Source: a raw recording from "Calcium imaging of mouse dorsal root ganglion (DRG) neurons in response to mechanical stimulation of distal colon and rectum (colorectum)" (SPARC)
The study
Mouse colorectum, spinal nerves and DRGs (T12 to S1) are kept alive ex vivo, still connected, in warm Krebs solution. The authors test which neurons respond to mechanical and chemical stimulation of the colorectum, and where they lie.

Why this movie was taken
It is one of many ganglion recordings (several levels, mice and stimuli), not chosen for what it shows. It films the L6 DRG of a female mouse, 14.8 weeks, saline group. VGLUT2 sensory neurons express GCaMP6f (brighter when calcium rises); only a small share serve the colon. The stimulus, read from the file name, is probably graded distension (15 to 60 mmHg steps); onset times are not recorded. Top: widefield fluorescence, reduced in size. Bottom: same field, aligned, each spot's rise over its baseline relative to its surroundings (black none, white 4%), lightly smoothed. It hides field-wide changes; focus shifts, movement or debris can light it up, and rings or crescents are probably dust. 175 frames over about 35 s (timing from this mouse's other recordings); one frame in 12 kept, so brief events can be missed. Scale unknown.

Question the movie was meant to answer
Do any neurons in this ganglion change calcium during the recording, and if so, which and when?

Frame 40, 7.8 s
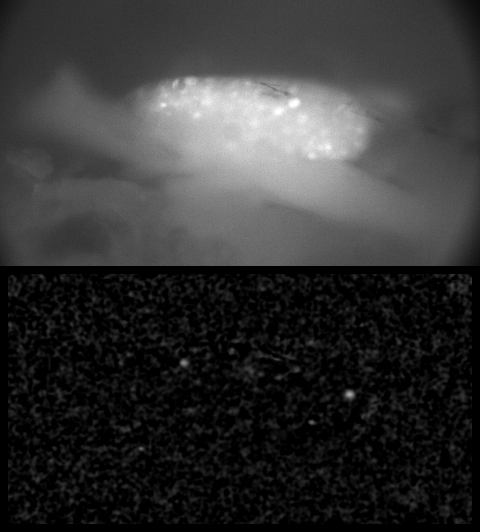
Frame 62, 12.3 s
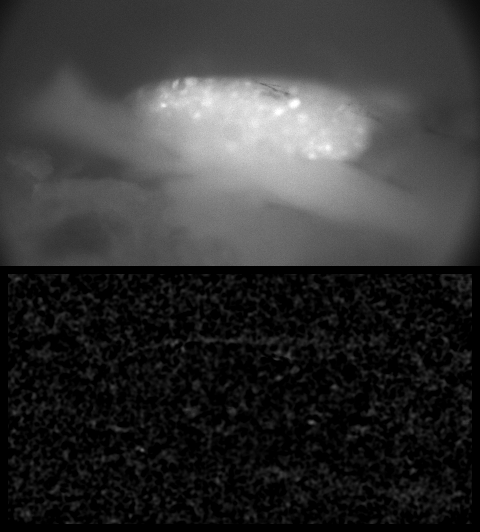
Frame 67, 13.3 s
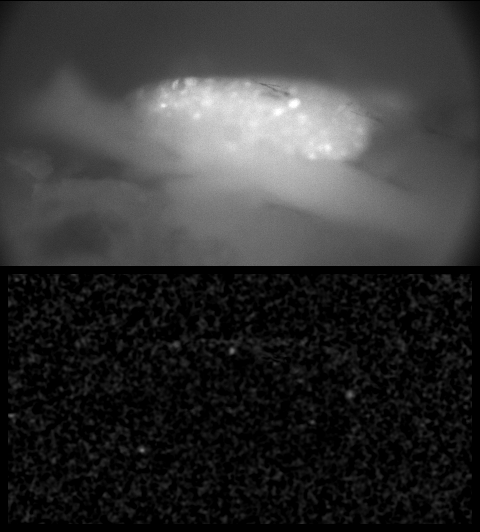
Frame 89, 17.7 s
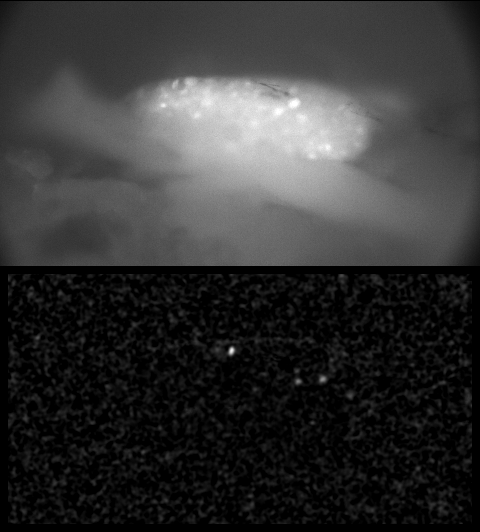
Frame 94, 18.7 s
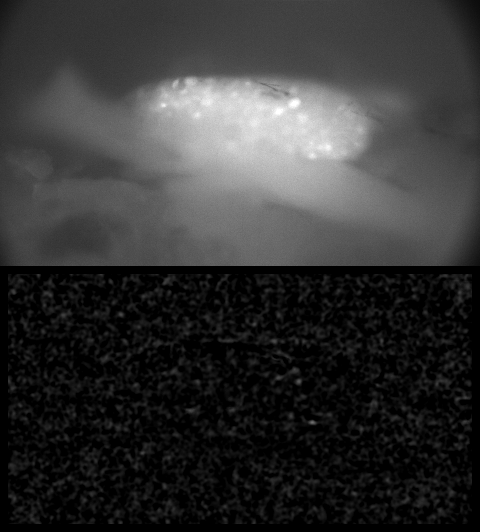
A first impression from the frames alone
The upper-edge neuron builds toward the end of each hold instead of adapting. Seen: its strongest signal comes late in three successive displacements, at about 10 to 10.5 s (hold 6.4 to 11.2 s), 17.7 s (hold 13.0 to 17.8 s) and 24.1 s (hold 19.4 to 24.2 s). In the second and third holds this follows an early signal and one or more dips. Other cells join late: the two neurons by the bright upper soma at 17.7 s and the lower-cluster neuron's second maximum at 24.1 s. A weak joint brightening of three responders at 30.2 to 30.6 s falls at the same phase of the fourth hold, though movement could cause it. Established: a simple stretch ending under constant pressure is expected to fire most at onset and then adapt. Inference: a delayed drive may add to the step, such as wall creep, a contraction evoked by distension, or build-up of excitability. Calcium accumulating during steady firing is less likely, because the signal dips before the late peak.

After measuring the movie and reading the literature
One gut-sensing neuron often peaks late during stretch
One sensory neuron responding to stretch of the mouse colon was more active late than early in 5 of 8 five-second stretch steps over two trials, but timing this loose could be chance, so it looks like waxing and waning activity rather than a fixed late response.

The spot is a neuron. At the upper edge of the L6 ganglion a soma-sized patch brightens by 4-5% during distension, and the same soma, found by registration, is active in a second distension trial and in both shear recordings of this mouse. Its signal survives a fit with shift and gain terms. Dust or drift do not explain it as a whole.

Does it build toward the end of each hold? No. Late exceeds early in 5 of 8 holds over two trials: 3 of 4 here (+3.1, +0.7, +1.2, -0.2%), 2 of 4 in the repeat (+1.9, +0.9, -0.3, 0.0). Several results weaken even that. Hold 1's timing is extrapolated, and a 0.6 s later start removes the effect. Hold 2 lies within the error of neighbouring edge positions and shrinks with wider windows. Sliding the hold times along each trace gives as many late holds in 9% of placements here and 39% in the repeat. So locking to the step is not established. Shear traces rarely give 3 of 4 late holds (3% and 0%), which speaks mildly for some link to distension.

The 'joining' cells add little. The lower-cluster neuron peaks early or midway, one neuron by the bright soma is late in hold 2 only, and the other fluctuates before any step. The fourth-hold brightening coincides with movement. In another mouse one L6 soma ramps in 2 of 3 steps; an S1 ganglion shows no consistent pattern.

The expectation of prompt adaptation was too strict: pelvic muscular afferents adapt slowly and respond to muscle contraction. The published Krebs lists no nifedipine, so contraction was possible. During shear the same cells wax and wane over seconds. In hold 2 of both trials this neuron and the lower-cluster one run in opposite directions (r -0.75, -0.80), but the other six holds vary from -0.43 to +0.68. My preferred inference, about 45%, is a slowly adapting afferent following changing wall strain; chance phase of ongoing fluctuation is close behind at 30%. Cause is untested.

One frame in 12 was kept, so brief events are missed, but a rise over seconds should not arise from that. The source text gives no within-step time course in the passages read; its Figure 6 could not be viewed. This is a modest case of known slow, fluctuating firing, and pressure, gut video and nifedipine would decide it.

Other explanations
1) Waxing and waning or bursting of the afferent whose phase falls late by chance (about 30%). For: bursts in shear movies, 9% and 39% phase placements, late phase lost in holds 3-4 of the repeat. Against: upward ramp in the first step of both trials; at least 3 of 4 late is rare (3%, 0%) in shear traces.
2) Delayed transduction, excitability build-up or indicator accumulation (about 15%). For: step-1 ramps, and similar ramps in one soma of another mouse. Against: dips before the late peaks in holds 2-3; transients of about 1.3 s in the source paper are short. My deconvolution assumed a 0.7 s decay, so it is illustrative only.
3) Pressure rising late in the step (about 7%). Against: the lower-cluster neuron peaks early or midway in the same steps. Not recorded.
4) Misregistration or focus (about 3% for the whole signal). Against: shift terms fitted, hold 1 nearly motionless. It remains possible for hold 2 alone and for frames 151-153.

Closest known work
Nearest opened: PMC6288476 (review, passages). Same: pelvic muscular afferents adapt slowly to maintained distension and are activated by muscle contraction; muscular-mucosal ones respond to distension or contraction and to mucosal distortion. Left as new: only the irregular late maximum within short steps in one L6 soma.
PMC3791392 (passages): maintained calcium discharge of mouse rectal afferent endings during maintained stretch, muscle paralysed with nifedipine and hexamethonium. Differs: endings, no late build-up in passages read.
PMC6513768 (opened): same method in L6 with nifedipine; distension traces in captions, figure not seen.
PMC7954293 (passages): infusion evokes reflex contractions of mouse colon, but waves over 50 s in vivo, slower than here.
PMC5739434 (not opened, abstract): bladder afferent activity related to transient muscle contractions.

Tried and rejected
Motion or focus as the sole cause: unlikely, but hold 2 lies within edge error. The two layers as simultaneous views of one trial: rejected, since hold times differ (65/97/129 against 53/85/118). Displacement creep as driver: within-hold correlation with corner brightness is 0.85, 0.31, 0.13, 0.29 and 0.20, -0.10, -0.03, 0.18, the 0.85 falling in a hold with negligible displacement. A late event shared by all cells: rejected; the lower-cluster neuron has +0.39, +0.18, -0.23, -0.09 here and +0.87, -0.78, -2.25, -0.52 in the repeat. Data reduction: one frame in 12 (0.2 s apart) can miss brief events and alias fast spikes, but should not by itself make a 2-4 s rise; the display panel's baseline and smoothing could distort phase, so traces came from the fluorescence panel, which is itself aligned, downsized and 8-bit, so small (below about 1%) differences are weak. Several literature searches found nothing closer.

